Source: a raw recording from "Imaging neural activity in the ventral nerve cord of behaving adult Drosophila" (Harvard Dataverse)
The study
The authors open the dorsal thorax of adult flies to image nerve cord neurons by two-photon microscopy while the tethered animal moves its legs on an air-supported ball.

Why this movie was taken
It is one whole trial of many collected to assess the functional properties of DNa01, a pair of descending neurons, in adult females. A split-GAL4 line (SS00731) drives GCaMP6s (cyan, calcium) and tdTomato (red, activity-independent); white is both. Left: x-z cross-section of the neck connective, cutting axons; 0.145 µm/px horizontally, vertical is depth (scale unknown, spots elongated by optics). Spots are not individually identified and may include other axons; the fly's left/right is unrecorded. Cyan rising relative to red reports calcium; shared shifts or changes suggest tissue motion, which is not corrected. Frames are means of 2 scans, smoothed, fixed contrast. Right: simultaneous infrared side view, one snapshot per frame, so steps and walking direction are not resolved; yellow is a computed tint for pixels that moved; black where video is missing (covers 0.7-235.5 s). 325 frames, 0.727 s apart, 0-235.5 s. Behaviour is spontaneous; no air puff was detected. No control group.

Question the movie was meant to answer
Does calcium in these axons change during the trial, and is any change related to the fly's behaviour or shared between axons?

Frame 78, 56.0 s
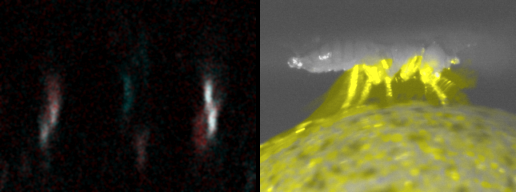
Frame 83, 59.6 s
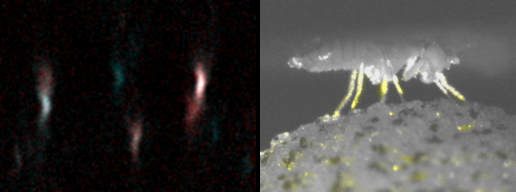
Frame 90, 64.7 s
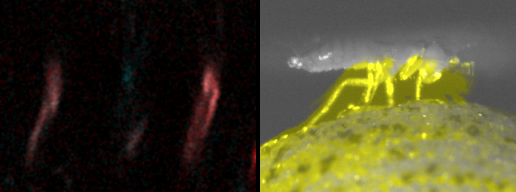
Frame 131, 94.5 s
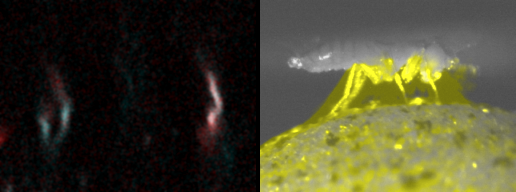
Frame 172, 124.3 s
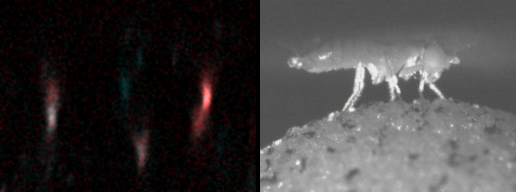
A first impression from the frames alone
The two sides trade calcium during uninterrupted movement. Frames show GCaMP6s relative to tdTomato rising in one axon while it falls in the other: 56.0-59.6 s, 93.8-94.5 s, near 99 s and 218-220.9 s, with legs and ball moving for most of these episodes. The notes give a correlation of about -0.7 during movement. Stops lower both axons, so a shared movement term and an opposing term seem to be superimposed. Known from other flies: the right-left DNa01 difference predicts turning (PMC12279373). Inference: a steering signal resolved in axons in the neck. Shared tissue motion should not drive the ratios in opposite directions.

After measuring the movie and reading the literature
In one fly, left-right walking axons trade calcium
In one of two flies, calcium in a neck axon on one side fell as it rose on the other during every walking-like bout long enough to test (14 of 14), and both sides fell at long stops; turning could not be measured here, so the link to steering rests on published work.

DNa01 neurons are a left-right pair carrying brain commands to the leg centres. The claim was that during uninterrupted movement the two axons exchange calcium, on top of a joint fall at stops, and that the exchange is a steering signal. The test that the second half needs, calcium difference against the ball's yaw, could not be run: the sensor traces are not in the movie. A substitute from motion streaks found no relation here, although it worked on synthetic images; it was too noisy to refute.

The exchange itself is real in this fly. Left-right correlation of the calcium-to-red ratio is negative in 8 of 8 movement bouts here and 6 of 6 in the same fly's other trial. Over sustained movement it is about -0.5, and about -0.65 from frame 78 onward. Clipped pixels, blob position and red brightness do not explain it, and red brightness itself is positively correlated between sides. Averaging two scans and smoothing should not set the sides against each other. At 4 of 4 longer stops both axons fall.

Several measurements limit it. Without trimming frames around stops the correlation in moving frames is about zero, and it grows steadily with trimming, from 0.02 to -0.72. Raw green shows only about -0.2 before red normalisation. Lags are broad, and high-passing weakens the other trial. The second fly mostly goes the other way: 1 of 4 bouts is negative and both trials are positive overall. Shortage of frames is not the reason, since no equally short window of the first fly reaches zero. The finding thus holds for one of two flies.

The likely cause is a shared walking drive plus an opposing steering drive, with weight from print rather than from this movie. The source paper reports that both axons are linked to walking, that left-only and right-only events accompany turns to the same side, and that the pair correlates at 0.53 over whole experiments in four flies. The nearest later study, PMC12778575, imaged the same pair with the same driver halves, found the right-left difference linearly related to turning, and plotted the right-left sum against forward speed with walking transitions excluded. The first reader's citation, PMC12279373, shows the right-left difference for DNa02.

What is left as new is small: a negative correlation within walking bouts in one fly, which a whole-trial correlation hides. It is a natural consequence of known results, and whether it reflects push-pull input is untested.

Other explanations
1. Tissue motion, masks, averaging or display. The ratio, not raw green, carries most of the effect (raw r -0.18 to -0.23), so red normalisation matters. Against an artefact: red is +0.67 correlated, green residuals after both reds give -0.47, and clipped pixels and positions do not explain it. Averaging 2 scans and smoothing blur in time and space and have no evident way to oppose the two sides (inference). Mixing with the red-dominated neighbour in each blob is not wholly excluded. About 8%.

2. Left-right alternation not tied to turning (mutual inhibition, unequal indicator saturation or decay). For: the right side plateaus; the streak test was null. Against: published turning relation. About 15%.

3. Slow drift of side preference or of indicator state. For: broad lags, and trial 1458 weakens on high-passing. Against: high-passed r -0.32 to -0.38 here, p below the resolution of the shifts; negative in every bout. About 7%.

4. A spot is not DNa01. For: identity not recorded, more than one process per blob. Against: both fall at stops. About 5%.

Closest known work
Nearest: PMC12778575 (opened, passages). Calcium imaging of DNa01 pairs with the same GAL4 halves; right-left difference linearly correlated with rotational velocity; plots right-left difference against rotation and right+left sum against forward velocity, in walking frames with transitions excluded. That is essentially the proposed analysis. Differs: the passages read do not give the left-right correlation itself.

PMC6197219 (opened, passages): same dataset, line and plane; walking-linked activity and side-specific turning events; whole-experiment r +0.53 only.

PMC12279373 (opened, passages): single-side DNa01 patch recordings predict ipsilateral steering and hyperpolarise at stops; its right-left difference and 'see-saw' model concern DNa02, so the first reader's citation is wrong on that point.

PMC9605690 (opened, passages): turn-encoding descending axons in the neck connective; cites DNa01 as steering.

Left as new: only the statement that the left-right correlation is negative within walking bouts, in one of two flies. Other search hits were seen as openings only.

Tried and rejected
Whole-trial correlation: 0.04 to 0.16, stops and trading cancel. Automatic ball-edge fit failed because legs cover the rim, so hand-set geometries were used. Streak-axis turn estimates: good on synthetic images, inconsistent between channels and trials on real ones. In trial 1458 sideways rho was 0.30-0.44 and yaw -0.17 to -0.26 (p 0.025-0.035), and in 1637 sideways about -0.3 to -0.4; these signs disagree between flies, come from many tests, and are not claimed. The idea that fly 2 merely had too few frames was tested and rejected. My earlier statement that long stops lower both sides in all movies was too wide: at one long stop of trial 1637 the right side fell only to 0.83.

